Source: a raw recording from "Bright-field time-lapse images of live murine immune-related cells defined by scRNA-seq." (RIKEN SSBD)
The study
The depositors filmed single live mouse cells in bright field, then isolated each with an automated cell picker and assigned its type by single-cell RNA sequencing. One set covers three cell lines (T cell, leukemia, hematopoietic progenitor), apparently imaged as a mixture (inferred from the file name); another covers primary blood CD4+ T, CD8+ T and B cells.

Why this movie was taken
It is one of many recordings pairing a cell's label-free appearance with its sequenced type. This cell was assigned to the hematopoietic progenitor line. Single greyscale panel, transmitted light, one focal plane, Nikon Ti2-E inverted microscope, 20x objective. Brightness is optical contrast and depends on focus; there is no reporter. 30 frames, 1 min apart, 0 to 29 min. The field is 32 x 32 µm, enlarged 4x from 100 x 100 px (0.08 µm per pixel as shown), with fixed contrast and no frames dropped or averaged. The crop appears re-centred on the cell in each frame (inferred), so travel across the dish cannot be read. No treatment, stimulus or control is recorded; medium, temperature and substrate are unknown. The recording was not chosen for any event.

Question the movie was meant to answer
What do the outline, size and internal texture of this cell look like over 29 min, and do they change?

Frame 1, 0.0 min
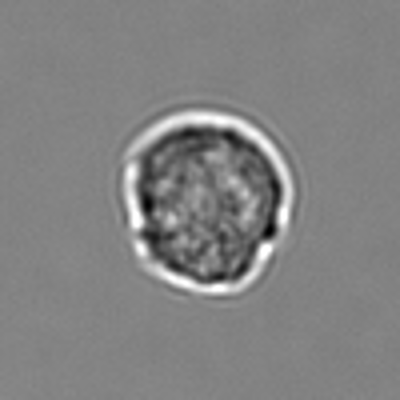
This hematopoietic progenitor is a blood-forming precursor of a cultured mouse line, assigned by sequencing rather than by any visible marker. Such cells usually grow in suspension or loosely attached, with a large nucleus and a thin shell of cytoplasm holding mitochondria, vesicles and ribosomes. Their shape is set by the actomyosin cortex under the plasma membrane: even tension rounds the cell, while local contraction or weakening produces furrows, blebs or protrusions. With no stimulus recorded, the movie probes spontaneous behaviour, namely how stable the outline, size and internal texture are over half an hour.

At the start the cell is alive-looking and compact, about 13 by 14 µm including its bright refractile rim, and its continuous boundary suggests an intact membrane. The cortex is not evenly tensed, though: the outline is smooth over most of the upper side but dents on both flanks, setting off a slightly narrower lower part. That could be a contractile waist, a broad protrusion beginning or retracting, or just an irregular resting shape; one frame cannot decide, and the shallow, off-centre dents are weak evidence for division. The interior is finely granular, probably organelles overlapping the nucleus, whose border I cannot trace with confidence.

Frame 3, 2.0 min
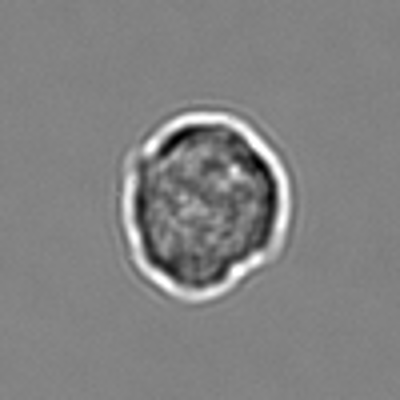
The progenitor is reshaping its surface within a minute or two while staying about the same size, so its cortex looks mechanically active. By 1 min the dent on the right flank has smoothed out and the cell tapers toward its lower end. By 2 min the left flank is smooth too, but notches indent the upper-left shoulder and the lower-right side. These lie within about 2 µm of a kink and a dent seen at 0 min, so the same places may be folding again. A dent that smooths out and returns a little displaced still argues against a contractile waist, since a cleavage furrow would hold its place and deepen.

The taper lasts longer than the dents: the lower end still stands about 0.6 µm beyond the mean radius at 2 min. Probably actomyosin tension and membrane protrusion vary around the periphery, with small folds opening and closing on a slower overall shape. Rolling of a loosely attached cell could bring other dents into view; a simple turn in the plane does not fit, because the dents do not shift together. The granules also change pattern each minute, through organelle movement, rolling or focus, so none can be followed.

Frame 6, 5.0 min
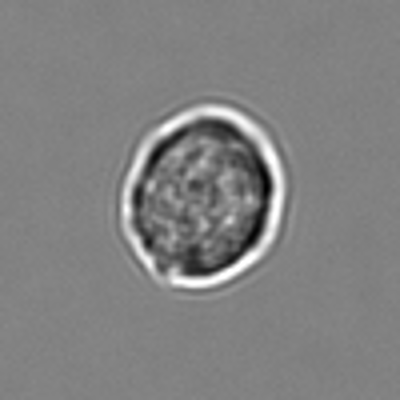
The progenitor pushes out a broad bulge and takes it back within about two minutes, which looks like blebbing. At 3 min its upper-right shoulder swells into a corner bounded by kinks. A faint arc runs just inside the new edge, possibly the old cortex left behind where membrane detached, though an organelle border or optical fringe could look the same. By 4 min the kinks have smoothed and the corner lies lower on the right flank; by 5 min that side is rounded again, while a small sharp step appears at the lower left.

In other cells, pressure inflates a bleb within seconds to tens of seconds, then actin and myosin reassemble beneath the membrane and pull it back. That timing fits here, and the corner's shift hints at a bleb travelling around the cell, but minute sampling cannot separate this from successive blebs or rolling. The overall size holds at about 13 by 15 µm with no loss of internal contrast, so the step is probably a fold or new bleb edge, not a rupture.

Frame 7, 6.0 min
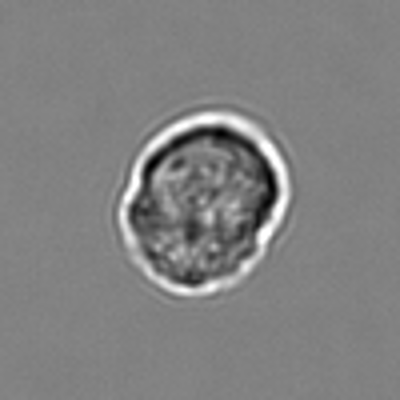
The progenitor now shows a smooth upper dome and a broad, granular lower lobe, so a shape that was already present has become sharper. The lower end has projected in every frame since 1 min, by about 0.6 to 0.8 µm beyond the mean radius, with a flatter flank on each side. Now dents mark the left flank and the lower right, and set it off as a lobe. The small step at the lower left has gone and the rim there is continuous, with no collapse or fading of the cell, which supports a transient fold or bleb edge, not a rupture.

A fresh bleb usually starts clear of organelles, but this lobe is full of granules. It is therefore more likely a wider protrusion into which cytoplasm has flowed, or cell body set off by tension at its neck. Its weaker inner dark border could mean a thinner edge or a different focal height. A faint arc under the dome might be the nuclear border, though this is uncertain.

The paired dents lie close to the flank dents of 0 min, so the same two sides may be pulling in repeatedly. They are still shallow and offset, and have not deepened steadily, so they remain weak evidence for division. Overall size barely changes, at about 14 by 15 µm.

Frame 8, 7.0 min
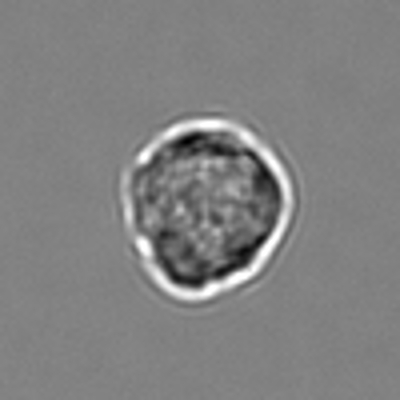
The progenitor has lost its sharp two-lobed look within a minute, but its lower end still projects. That end stands about 0.7 µm beyond the mean radius, as it has since 1 min; what has changed is that the right flank has straightened and the dents beside the lobe have opened. This weakens the idea of a tightening constriction further, since a cleavage furrow would deepen and not dissolve.

On the left flank a stretch about 7 µm wide lies between two sharp kinks. Its rim is faint and its inner border weak, but it hardly bulges: it is still slightly inside the mean radius. It may be a thin fold or shallow bleb, or simply an edge at another height. Because the lower end stays where it was, this stretch is better read as a separate local change than as the lower lobe moving clockwise. A bulge circulating around the cell, as in the circus movements of other blebbing cells, is therefore only weakly suggested by the earlier corner's shift.

A dark line lies beneath a paler crescent at the upper right, perhaps old cortex under a small bleb, or merely focus. Overall size holds at about 14 by 15 µm, so cytoplasm is probably being redistributed without obvious swelling.

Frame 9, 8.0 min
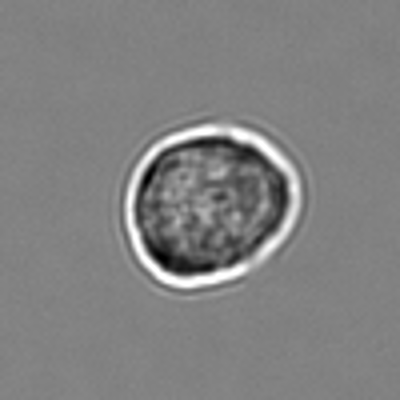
The progenitor loses the extended lower end that it had kept for about seven minutes, and now tapers toward a blunt end on the right. Its long axis has swung by about 50 degrees in one minute, while the left flank with its two kinks has become a smooth arc. The new end lies between a flattened upper-right side and a straight lower-right side, probably where tension is higher on the flanks than at the tip. Cytoplasm has probably shifted from one end to the other, although a roll would look similar.

The smooth left arc has a strong dark inner border, but this cannot be read as rebuilt cortex. The cortex is typically about 200 nm thick (PMC8263306), too thin to resolve here, and the dark line is a fringe that also depends on edge slope and focus.

The change of end gives no support to a bulge moving steadily clockwise, which should now be near the upper left, where the shoulder is smooth. A pale arc inside the right end might be the nuclear border, old cortex or a fringe. The outline has shortened to about 14 by 13 µm, which may reflect a taller shape or a turn, and need not mean lost volume. No furrow persists.

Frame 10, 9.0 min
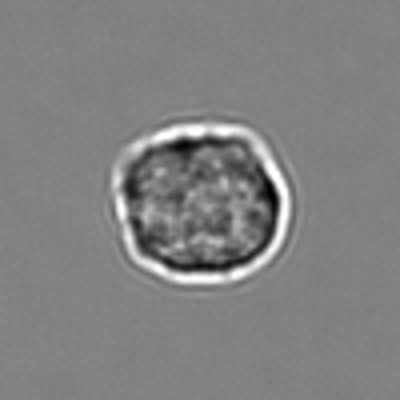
The progenitor has pulled in its blunt right end and now pushes outward at the upper left, so the site of protrusion has switched sides within a minute. The right flank is rounder. The upper-left shoulder has swollen into a broad corner with a fainter rim, perhaps because cortex there yielded, or because its edge is thinner or at another height. A smaller corner also forms at the upper right, above a shallow dent.

A bulge at the upper left is where the clockwise idea predicted one, but a minute late and after a smooth interval. With two corners at once, separate, patchy cortical events still fit better, though rolling could contribute.

The pale arc seen inside the right end is gone. That slightly weakens a nuclear-border reading, although turning or focus could hide it. The outline stays about 14 by 13 µm, so the shape changes without obvious swelling or shrinkage.

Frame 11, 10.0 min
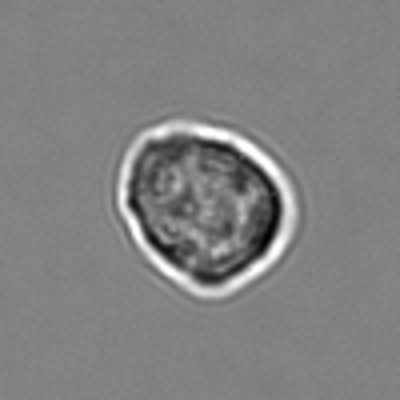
The progenitor keeps its upper-left protrusion while drawing in the sides beside it, so this bulge outlasts the minute-long ones. The shoulder is now a rounded lobe, about 0.7 µm beyond the mean radius, between a kink on the left flank and another near the top. Its inner border is weak, so its edge may be thinner or at another height. The upper-right corner and dent have smoothed into a taut slope. The lower-left side has straightened, and a blunt tip now points downward, probably where cytoplasm was displaced as the flanks tightened.

A circulating bulge should have moved well toward the top by now, but this one has shifted little, further weakening the circus-movement idea. Rolling could still contribute.

A ring about 3 µm wide appears near the lobe, possibly a vacuole, but similar fringes elsewhere suggest granules slipping out of focus. The outline is about 14 by 14 µm, without clear swelling.

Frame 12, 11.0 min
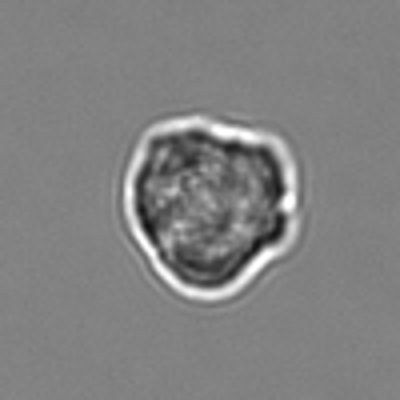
The progenitor is now protruding at several places at once, its most irregular outline so far. The taut upper-right slope has given way within a minute to a broad shoulder. Below it on the right flank sits a small lobe about 4 µm wide, divided from the shoulder by a narrow, bright cleft. The cleft probably marks a membrane fold where two bulges meet, or a patch of cortex still holding while its neighbours yielded. The opposite flank is smooth, so this does not look like a division furrow.

The upper-left protrusion persists with a weak inner border, although its left-flank kink has smoothed, and the lower tip has broadened into a rounded lobe. New bulges arising while an older one stays put favour separate cortical events over one circulating bulge, though rolling may add to the change.

A fine arc follows the lower edge, possibly old cortex or an optical fringe. The earlier ring is no longer recognisable, which weakens the vacuole reading. Overall size holds at about 14 by 14 µm.

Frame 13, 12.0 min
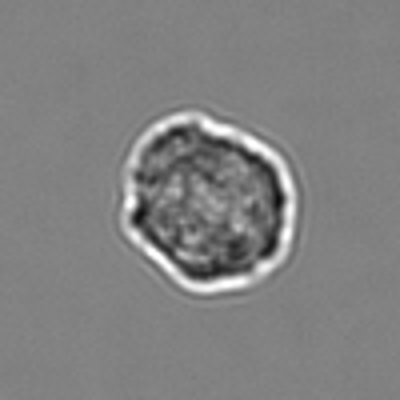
The progenitor has smoothed its right flank and put new folds on the left, so the small folds at 11 min were short-lived while the larger shoulder persists. The right-hand cleft and its lobe are gone, replaced by an even arc. The upper-left protrusion, now in its fourth minute, has rounded into a lobe about 8 µm wide, between a persistent kink near the top and a new bright notch on the left flank. A small corner juts out below that notch.

The new notch and corner nearly mirror those lost on the right, so rolling deserves some weight. The granules, however, do not line up under any turn in the plane, so a simple half-turn is unlikely and a roll would have to tip another face into view. The top kink and the slope beside it stay put, which favours local remodelling, perhaps by cortex tightening on one side and yielding on the other.

A dark arc under the lobe could be old cortex or a nuclear edge. The lower arc seen before has not persisted in the same form. Overall size holds at about 14 by 14.5 µm, without clear swelling.

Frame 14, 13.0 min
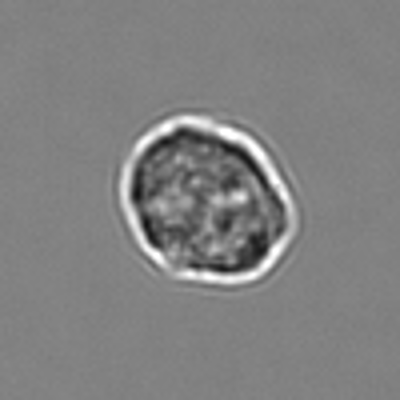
The progenitor has smoothed the folds on its left side and started a new bulge on the right, so small surface events come and go while the larger shape holds. The left-flank notch and corner lasted no more than about a minute. The upper-left lobe has lost the notch that bounded it and now runs into a smooth flank, but it has not been drawn in: that shoulder still stands about 0.5 µm beyond the mean radius, as at 12 min.

On the right flank a blunt corner, about 4 to 5 µm wide, now projects below a straightened upper-right side. Its inner border is weak, and a pale arc beneath it continues the curve of the cell body, as expected if membrane lifted off the old cortex. A similar arc accompanied the blunt right end at 8 min. Optical fringing could mimic it, and a nuclear border is not excluded. A smaller corner with a weak inner border sits at the lower left.

Rolling could contribute to the changing sides, but the softened top angle stays roughly in place. The outline is about 14 by 13.5 µm, without clear swelling.

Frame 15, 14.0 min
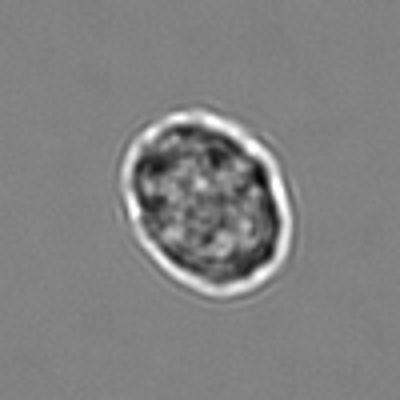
The progenitor has drawn in both small corners from 13 min and become a fairly smooth, slanted oval. It is now clearly elongated, about 1.2 times as long as wide, along the line joining the upper-left shoulder to the lower right. The shoulder has stood out since about 10 min and is now matched by an extended opposite end, so the cell keeps one long axis for several minutes while smaller folds pass. The right-hand corner has flattened into a steep flank, and the pale arc beneath it is gone. That fits old cortex dismantled after a bleb settled, although a focus shift could also hide the arc.

The lower-left corner has likewise become a taut slope. Cytoplasm was probably pushed along the long axis as the two sides tightened. Only shallow kinks remain, at the upper right and on the left flank. The upper-left shoulder has a patchy inner border, which may mean a thinner edge or another height.

The granules are again rearranged, so a partial roll could contribute. Height is about 15 µm and width 14 µm, a shape change without clear swelling.

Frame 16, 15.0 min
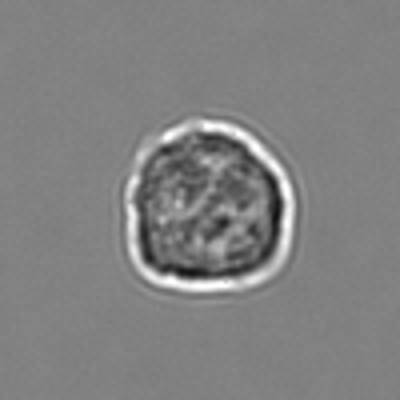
The progenitor loses its slanted oval shape and becomes a broad-based dome, giving up the upper-left shoulder that it had pushed out for about five minutes. That shoulder falls from about 0.7 to 0.2 µm beyond the mean radius, and the lower tip has drawn in too. The taut lower-left slope has filled out into a rounded corner, probably as cytoplasm shifted sideways. This corner has a strong dark inner border although it has just expanded, so a weak border is not a reliable sign of recent expansion. A roll that brought another side into profile could look similar.

The upper-left rim has faded over a short stretch, with a faint outward swelling between small kinks, perhaps a thin new bleb or an edge at another height. The interior keeps its contrast, so rupture is unlikely.

A pale diagonal band now crosses the granules, possibly a nuclear fold or a gap between organelles, but one frame cannot tell. Height falls to about 14 µm with width near 13.5 µm, and the projected area is unchanged.

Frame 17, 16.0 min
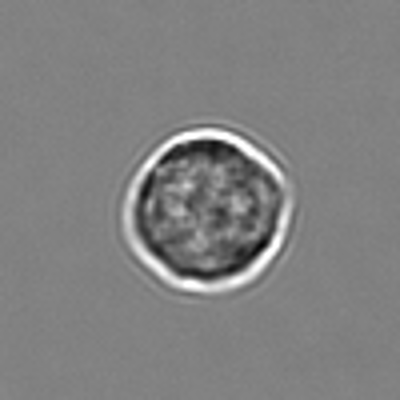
The progenitor rounds up and shrinks in profile within a minute. Its outline is one of the most circular so far, and its projected area falls by about 12 percent, from 155 to 136 µm². A cell that pulls in its bulges evenly and stands taller would look like this without losing volume; a change of focus is less likely because the rim stays sharp, though real volume loss cannot be excluded. The faded upper-left shoulder has regained a continuous rim, which argues against lasting membrane damage there. The lower-left corner has drawn in to a taut slope, leaving only a slight kink near the bottom.

At the upper right, the cell forms a blunt corner where the rim fades and the inner border weakens. A short pale arc lies just inside, as beneath the right-hand bulges at 8 and 13 min, so membrane may be lifting off old cortex again, or an optical fringe may follow the corner. A roll carrying the weak sector across could look similar.

The diagonal band is gone, so it was probably not a stable nuclear fold, unless turning or focus hides it. The outline is about 13.5 by 13 µm.

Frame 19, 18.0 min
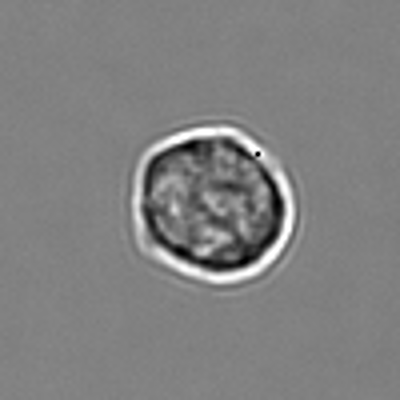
The progenitor stays compact and makes only small, brief bulges on a nearly round body. Its profile reaches its minimum here, about 129 to 130 µm², roughly a sixth below its usual size before 16 min. The contraction of the outline therefore lasts several minutes. Rounding upward could explain it without volume loss.

At 17 min the upper-right corner has been drawn in and a new bulge stands at the lower left. It is lumpy, with a patchy rim and a dark granule inside, and a curved band continues the cell body beneath it. Membrane probably lifted off old cortex there, though the concentric arcs inside the cell suggest that focus also shifted. By 18 min only a small, faint corner is left outside the dark inner border, so the bulge has mostly settled back, or its thin edge lies at another height. The upper-left shoulder has become angular, and the upper-right rim is slightly weak (the pinpoint on it is probably an image artefact).

The weak sector has again swapped sides, so rolling remains possible. The outline is about 13 by 12.5 µm, the smallest so far.

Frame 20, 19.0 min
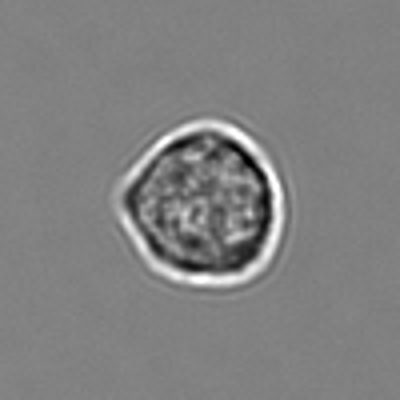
The progenitor has drawn its left side out into a single point, a different form from the rounded bulges seen before. The two left-hand corners of 18 min are both gone, replaced by taut, nearly straight slopes that meet midway between them. A simple turn in the plane would have carried both corners along, so this is probably local remodelling, although rolling out of the plane could contribute.

Internal pressure tends to inflate a rounded bleb, so the point may instead mark membrane pulled at a small attachment, or a narrow actin-supported protrusion. No fibre is visible to support attachment. The rim fades at the tip while a softened dark inner border follows it outward, so cytoplasm probably extends into the tip and its edge is thin or at another height.

The upper-right rim is again continuous, arguing against lasting damage there. The profile is growing back but has not fully recovered: its area is about 138 µm², against 130 a minute earlier and about 150 before the cell rounded up, and part of its 14 µm width is the point itself.

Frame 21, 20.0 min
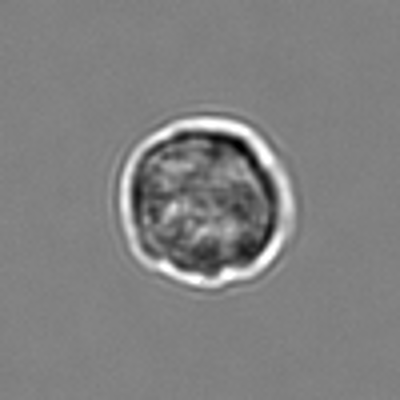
The progenitor has lost its left-hand point within a minute, and that flank has filled out into a smooth arc. The straight slopes beside the point rounded outward as it went, as expected if a small attachment let go and the tension eased. A narrow protrusion that spread and was absorbed, or a roll, would look similar, so attachment stays a guess. At the same time the profile regains its earlier area, about 150 µm², so the compact phase since 16 min was reversible and more likely a change of height than a lasting loss of volume.

The surface is now uneven elsewhere. Along the lower edge, two sharp notches about 5 µm apart set off a shallow lobe with dark, granular contents reaching its edge, so cytoplasm has probably entered it. On the right flank, the cell bulges below a kink where the rim fades, yet a dark inner border still runs beneath, perhaps the edge of the body behind a thin, slightly lifted membrane.

The notches lie on the same side and do not pinch the cell across its middle, giving no support for division. The outline is about 14 by 14 µm.

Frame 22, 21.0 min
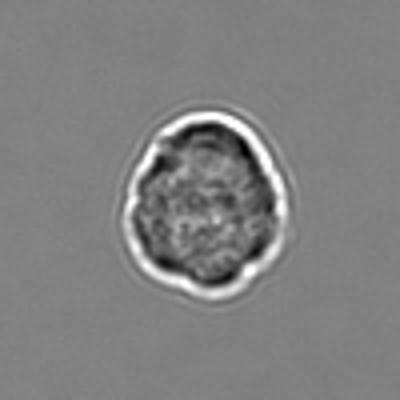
The progenitor has lengthened and narrowed into a pear shape within a minute, with the small lobe at its lower end still pushing out. That lobe remains about 5 µm wide between its two notches, but it projects further, about 0.5 µm beyond the mean radius, and is still granular. Cytoplasm has probably continued to enter it, although rolling could bring it into fuller profile; its dark inner border cannot show whether cortex has formed there.

The right-flank bulge has drawn in and the upper sides now slope steeply toward a domed top, as expected if tightening flanks displaced cytoplasm toward both ends. The upper-left edge is disturbed again: a gap in the dark inner border lies beside a small kink, perhaps a fold or new bleb edge. A dark arc under the dome could be old cortex, a nuclear edge or an optical fringe.

Small dents now face each other across the flanks but are too shallow to suggest a division furrow. Height rises to about 15 µm while width falls to 13 µm and projected area stays near 150 µm², favouring redistribution over swelling. The finer granule pattern may reflect rolling or focus.

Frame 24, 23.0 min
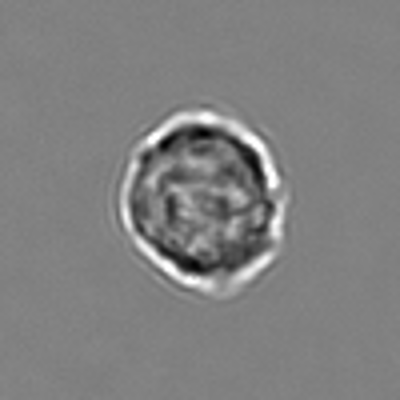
The progenitor smooths away the notches around its lower lobe, then its right flank becomes disrupted. By 22 min both notches have opened out and the cell is a blunt polygon, with a new corner on the right flank over a dark patch. The lobe has merged into the body, but the lower end has not been pulled in: it still stands about 0.5 µm beyond the mean radius at 22 and 23 min. So the small folds are brief while the elongated shape begun at 21 min holds.

By 23 min the rim is interrupted at the right-hand corner and again about 4 µm below it. A dark line curves roughly 3 µm inward from the upper break, probably a membrane fold or the edge of a small bleb overlapping the body. The rim also fades at the lower tip, as at earlier thin or out-of-plane edges. The interior keeps its contrast and the profile is about 13 by 15 µm, so rupture is unlikely.

The granules now form coarser bands, which may reflect focus or rolling more than reorganised organelles.

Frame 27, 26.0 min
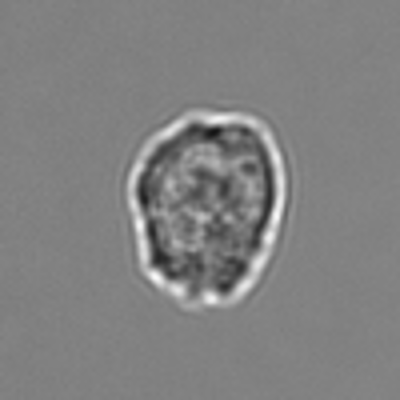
The progenitor resolves the broken right flank and draws out into its longest profile so far, about 12.5 by 16 µm. By 24 min the inward dark line is gone and that flank is a broad lobe below a sharp kink. This supports a fold or small bleb edge over rupture. The kink opens out by 25 min, and by 26 min the whole right side is a smooth, taut arc. Tightening flanks probably displaced cytoplasm toward both ends, carrying further the elongation begun at 21 min: the cell is now about 1.3 times as long as wide. A roll or lower cell height could also lengthen the outline.

The lower tip behaves differently: a faded or notched rim stays near it from 23 to 26 min while the flanks remodel. A persistent thin patch, fold or small attachment could explain this. Granular contents still fill that narrower end, and the notch does not cross the middle, so it gives no support for division.

The bright rim and dark inner border have both weakened around the whole cell by 26 min. A flatter edge or a small focus shift could cause this, so faint edges are now poorer evidence for blebs.

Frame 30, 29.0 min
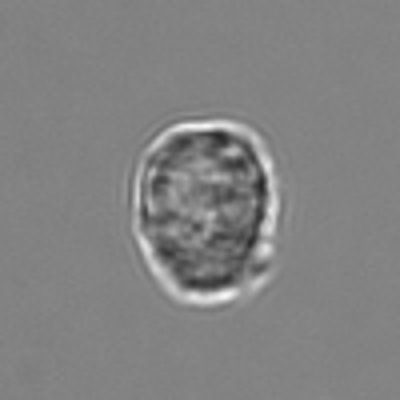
The progenitor gives its clearest bleb-like sequence here while staying elongated. At 27 min the notched lower tip has closed and a small, pale bulge juts out beside it. A dark arc crosses the bulge's base, as expected if membrane lifted off old cortex. By 28 min that arc is gone and the end is a broad, granular lobe, so cytoplasm probably flowed in as the old cortex was dismantled. Rolling could contribute. The upper-right rim, broken at 27 min, also becomes continuous.

By 29 min the lobe has merged into a tapered oval and its neck has vanished, so again no division furrow persists. On the lower right, a blister about 2 to 3 µm wide with a faint rim lies outside the dark body border: a new bleb, or membrane left behind as the lobe tightened.

The profile ends about 12 by 15 µm, still about 1.3 times as long as wide. The rim has kept fading, to about two thirds of its early contrast, while the granules keep most of theirs. A flatter edge or focus drift fits better than a loss of cell contents. Across 29 min small folds change each minute, broader shapes last for several minutes, and projected area varies between about 129 and 161 µm² without visible rupture or division.

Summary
This hematopoietic progenitor remodels its surface continually, on two time scales. Small notches, corners and bulges appear and vanish within a minute or two, while broader shapes last several minutes. The lower end projected from 1 to 7 min between flattened or dented flanks, then was lost at 8 min. An upper-left shoulder formed at 9 min, stood out clearly from 10 to 14 min, and sank by 15 min. The cell then rounded up, and its projected area fell from 155 to about 130 µm² at 17 to 18 min before returning to 150 µm² by 20 min. It drew out one point at 19 min. From 21 min it elongated, reaching about 1.3 times as long as wide by 26 min and staying so to the end. The clearest bleb-like sequence ran from 27 to 28 min, and a small blister remained at 29 min. Internal pressure acting against an uneven actomyosin cortex probably drives this, but nothing in the movie reports cortex, tension or pressure. I saw no rupture or division, although rolling out of the plane could explain some changes.

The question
The movie answers the question partly. The outline clearly changes: dented (0 min), two-lobed (6 min), slanted oval (14 min), nearly round (16 to 18 min), pear-shaped (21 min) and elongated (26 to 29 min). Its shape resembles that of the minute before but has little in common with that of five minutes earlier. Size is steadier: the projected area averages 149 µm² and ranges from 129 to 161 µm², with one clear, reversible dip and no sustained trend. One focal plane cannot show whether volume is constant. The interior stays granular and keeps most of its contrast, but its pattern is rearranged from one minute to the next. No turn in the plane brings the granules back into register, so simple turning is not the cause; organelle movement, rolling out of the plane and focus remain. A sister cell of the same line that stays round for most of its recording also changes its granule pattern each minute, so visible reshaping is not needed for it. The rim fades by about a third over the last minutes, probably through a flatter edge or focus.

Among three other cells of this line, one stays mostly smooth and round and two reshape strongly. This activity is therefore not unique to this cell, nor shown by all. All three look smaller, at about 110 to 117 µm², although differences in focus affect the comparison for two of them.

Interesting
1. Broad poles persist for five to nine minutes (1 to 7, 10 to 14 and 21 to 29 min) under folds that last a minute or two. This could mean that slowly varying cortical tension sets the axis while blebs and folds ride on it, or that the cell rests in one orientation and then rolls. I am confident about the persistence but not its cause. Labelled myosin and a surface-bound bead imaged every second would separate these, and mild myosin inhibition would test dependence on contraction.

2. Pale or dark lines lie beneath several bulges (8, 13 and 27 min). They could be old cortex left as membrane lifts off, with moderate confidence at 27 min and low confidence earlier, since nuclear edges or fringes look similar. The dark line just inside the rim is no guide to the cortex: it is no weaker after bulging than elsewhere, and the cortex, typically about 200 nm thick (PMC8263306), is too thin to resolve here. The timing does fit blebs in other cells, which expand for 10 to 30 s and retract over 1 to 2 min (PMC4632591). Membrane, F-actin and DNA labels would tell.

3. The left side forms one point at 19 min, absent by 20 min. A small attachment pulling and releasing, or an actin-supported protrusion, could explain it; confidence in either is low. Interference reflection microscopy with an F-actin label, on adhesive versus non-adhesive surfaces, would test this.

